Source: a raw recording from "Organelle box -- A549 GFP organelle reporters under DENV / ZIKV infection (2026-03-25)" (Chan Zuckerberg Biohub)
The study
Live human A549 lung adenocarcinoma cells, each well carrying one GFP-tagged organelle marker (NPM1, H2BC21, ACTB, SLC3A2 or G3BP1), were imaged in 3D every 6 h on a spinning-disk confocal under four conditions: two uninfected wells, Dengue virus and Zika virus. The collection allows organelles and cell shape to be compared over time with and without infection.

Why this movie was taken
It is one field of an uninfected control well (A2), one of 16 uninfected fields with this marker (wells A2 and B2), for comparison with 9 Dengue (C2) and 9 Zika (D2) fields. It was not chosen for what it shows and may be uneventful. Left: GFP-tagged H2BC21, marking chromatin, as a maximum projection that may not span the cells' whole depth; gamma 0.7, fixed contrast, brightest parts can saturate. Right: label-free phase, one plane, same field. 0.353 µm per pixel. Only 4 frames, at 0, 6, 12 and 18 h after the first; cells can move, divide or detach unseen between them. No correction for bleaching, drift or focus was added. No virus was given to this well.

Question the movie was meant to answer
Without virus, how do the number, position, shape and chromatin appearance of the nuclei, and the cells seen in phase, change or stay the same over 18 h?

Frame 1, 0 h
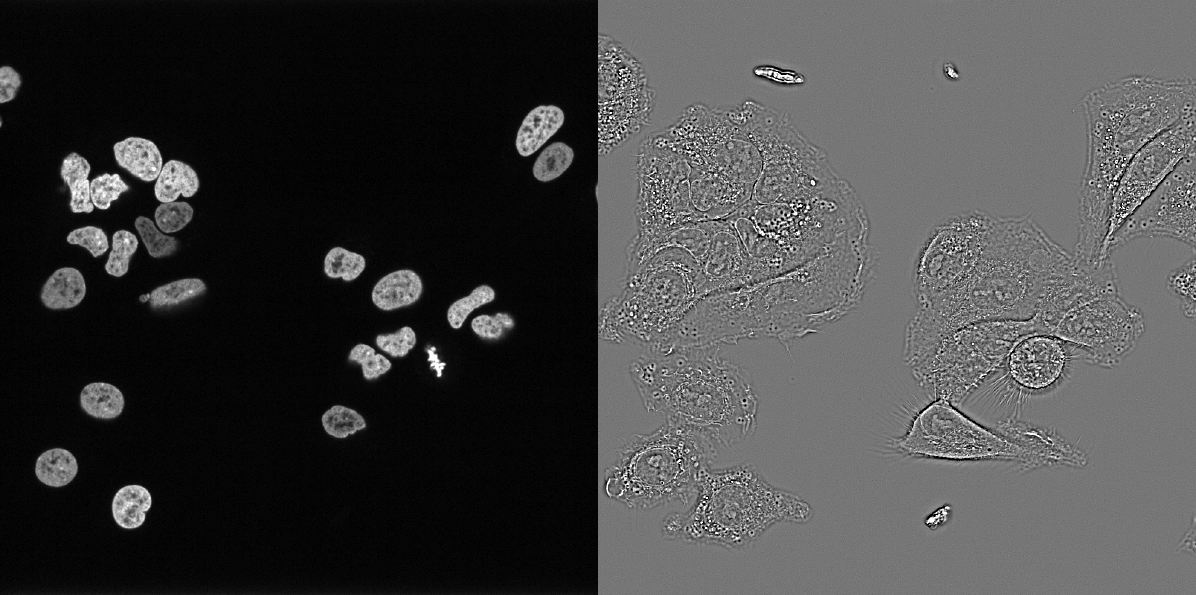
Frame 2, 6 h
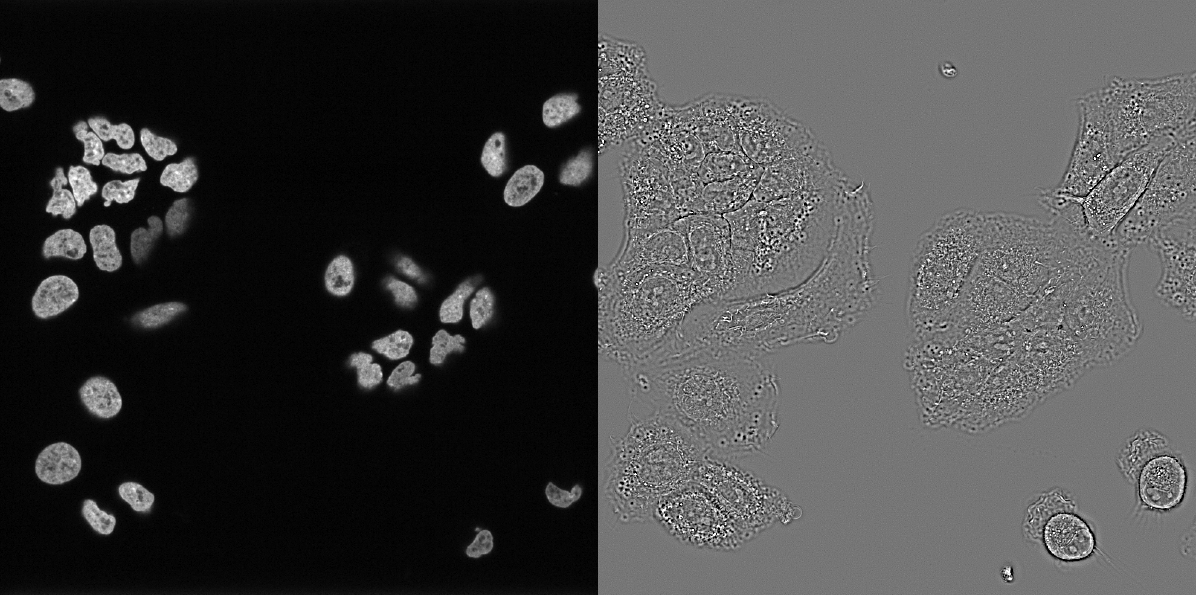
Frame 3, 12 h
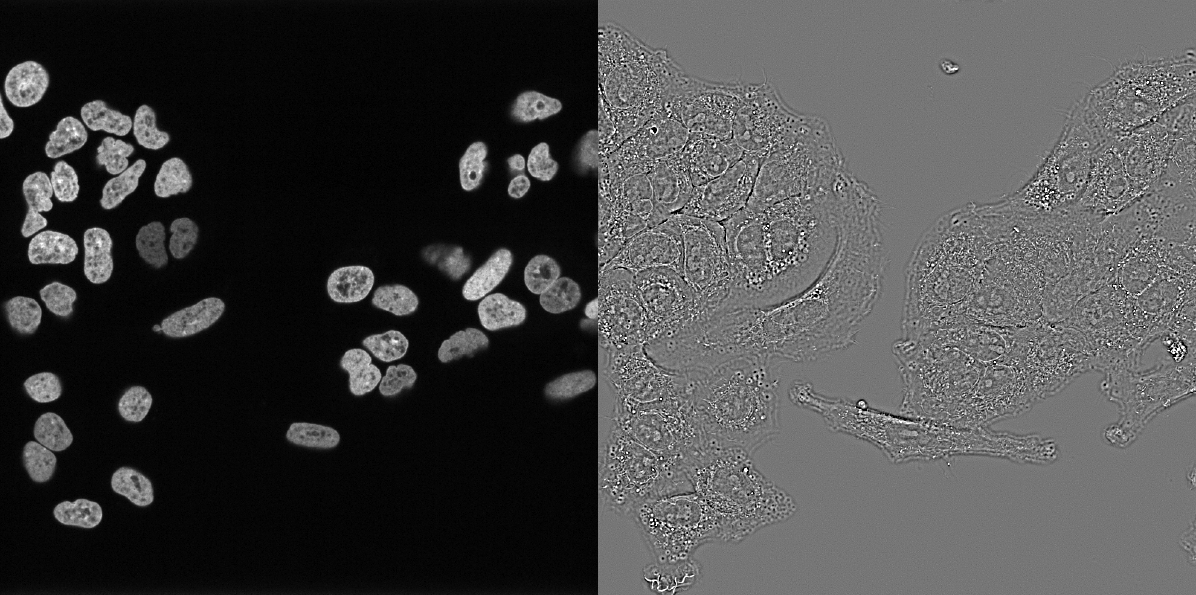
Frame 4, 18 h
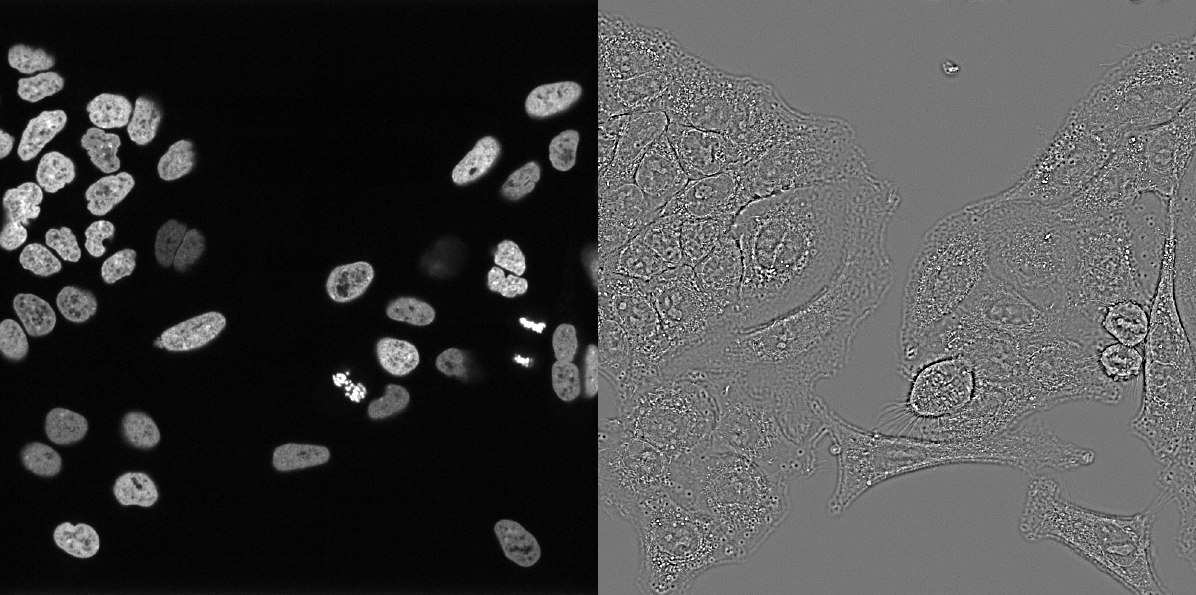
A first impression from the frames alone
A dim, probably binucleate cell stays undivided and loses H2B signal while its neighbours divide. Frames: two dim nuclei lie side by side at all four times. They are close at 0 h, slightly apart at 6 h, side by side at 12 h and touching at 18 h. At 12 and 18 h both sit inside one ring of vesicles with no visible border between them. Earlier measurement in these notes put their signal about 40% lower at 18 h than at 0 h, while the field median barely changed. They stay dim when sharp, so blur alone does not explain it. Neighbouring bright nuclei divide over the same period. Inference: a cell that failed cytokinesis or fused may have left the cycle and cut replication-linked histone expression, so H2B-GFP dilutes or turns over without replacement. A drop without division would be unusual for a stable core histone. Reporter silencing or partial depth remain possible.

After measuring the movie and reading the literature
Dim, undivided paired nuclei slowly lose histone label
One dim cell that looks to have two nuclei did not visibly divide for 18 hours and its glowing histone signal fell by about a quarter; the three dim pairs measured all faded, but so did some single nuclei, so having two nuclei does not by itself explain it and the cause was not tested.

What is missing comes first: no DNA, membrane, full-depth or bleaching measurement exists here, so the cause of the fading is untested.

The pair is real. In the upper-left island two dim nuclei stay side by side at all four times. By 12 and 18 h one ring of vesicles encloses both, with no visible cell border, so one binucleate cell is likely. No mitosis is seen, while the field's nuclear count rises.

Both nuclei lose about 25% in median signal (164 to 123, 212 to 157), only 8-10% of it by 12 h. The summed signal falls 29 to 39% depending on the mask. The maximum projection may not span the cell, and it matters: the sum fell 29% at 6 h, when the pair was blurred, then rebounded. Medians moved only 3-4% in that blur, so focus is unlikely to explain everything, but the pair is softer at 18 h too. The field median is nearly unchanged and an adjacent undivided nucleus brightens.

All three dim pairs measured faded: this one, one in the same uninfected well and one in a Dengue well. The Dengue-well pair's sum first rose, and the other pair's was flat from 6 to 12 h. Dim nuclei have dim neighbours more often than chance, but sisters sharing low expression would give that as well.

Two nuclei in one cell are not needed for fading. Of 17 usable tracks, 7 fell at least 25%, 7 stayed within 5% and 3 rose; two of the fallers are in Dengue-well pairs. Of three faders outside pairs checked by eye, one is from an uninfected well, and its nucleus also spread. Starting brightness did not predict fading. Two nuclei in one Zika-well field faded for 12 h, then roughly doubled in summed signal without dividing. I read that as S phase, without a DNA marker and without an uninfected example.

My best account, about even odds, is a low-expressing, probably binucleate cell that made little new tagged histone during filming. Lasting arrest remains possible, but 18 h without division cannot show it. Uniform bleaching alone does not fit the flat tracks.

The nearest work opened, PMC4411797, finds H2B protein made mainly with DNA replication, but could not resolve this isoform. Bulk turnover matches cell doubling (PMC3004898), and histones are long-lived in most non-dividing cells (PMC5814408). What is left as new is small: fading in three dim pairs, at a speed bleaching might explain. The record has no paper and none was found.

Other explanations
Likelihoods overlap; the causes can combine.
1. Durable cell-cycle exit after failed cytokinesis or fusion, with histone synthesis shut down (first reader): about 20%, untested. For: probable binucleation, no division in 18 h, 3 of 3 dim pairs fading. Against: 18 h is too short to show arrest; nuclei outside pairs fade as much; reversal in 2 ZIKV_5 nuclei. A bright contiguous pair in uninfected1_7 is weak counter-evidence because its cell border is uncertain.
2. Clonal low expression or reporter silencing: about 25%, untested. For: across six fields, including three virus-well fields, sharp dim nuclei (<0.5 of field median) have a dim nearest neighbour more than shuffled labels predict: 6 of 15 vs 0.48, 8 of 15 vs 0.50, 4 of 14 vs 0.47 at 0, 12 and 18 h (p=0.0006, <0.0002, 0.013). Frames re-count the same nuclei, so these are not independent. Sister cells or binucleates would both give this.
3. Partial depth or focus: main cause about 15%; probably contributes at 6 and 18 h. Against as sole cause generally: the sharp uninfected1_7 pair falls 130>114>94>83 and 84>75>70>67.
4. Uniform photobleaching alone: under 10%. 7 of 17 tracks stay within 5% while 7 fall at least 25%. Bleaching unmasked where synthesis is absent remains possible and unmeasured.
5. Two adjacent mononuclear sisters, not one cell: about 15%, on phase appearance only.

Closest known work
NEAREST: PMC4411797 (passages opened). Same: covers H2B type 2-E, the tagged gene; H2B1D protein synthesis largely stops when DNA synthesis is blocked. Differs: HeLa and myogenic populations, no imaging, and H2B2E could not be resolved separately, so its own behaviour is inferred. Left as new: only the per-nucleus fading of tagged H2B in 3 dim pairs without division.
PMC3661734 (passages opened): p53-induced arrest and irradiation (A549 for irradiation) lower total histone transcripts but raise spliced/polyadenylated transcripts of some H2B genes. Differs: RNA, no single cells or binucleates.
PMC3004898 (passages opened): bulk H2B turnover in HeLa about 0.63-0.64 per day, matching doubling; says histone half-lives are days. Differs: dividing population, mass spectrometry.
PMC5814408 (passages opened): very slow histone turnover in most non-dividing primary cells, fast exceptions in hepatocytes. Differs: cells and method.
PMC554097 and PMC8881269 (abstracts only): disagree on whether failed division or tetraploidy leads to arrest.
None of the passages read reports this observation; the search was short.

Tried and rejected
- Automatic segmentation merged the pair at 18 h; seeded watersheds failed on some pairs; replaced by half-plane splits.
- Fixed-disk medians gave main -21 and -26% but missed nuclei elsewhere because centres were hand-placed; not used for other movies.
- Brightness against fold change: rho 0.10, p 0.68, n=18. Came out against 'dimmer nuclei fade more', though it included one mislink (5.21) and another doubtful link (1.45).
- An intended exclusion of doubtful tracks in that call did not fully work; the 17-track count removes only the obvious mislink.
- No lineage tracking: 'neighbours divide' rests on rising counts and visible mitoses.
- Bleaching, full z-stack sums, EdU, membrane and p21 tests could not be run. The DENV_3 dim pair was not measured, and pairs were not compared quantitatively with confirmed bright binucleates.

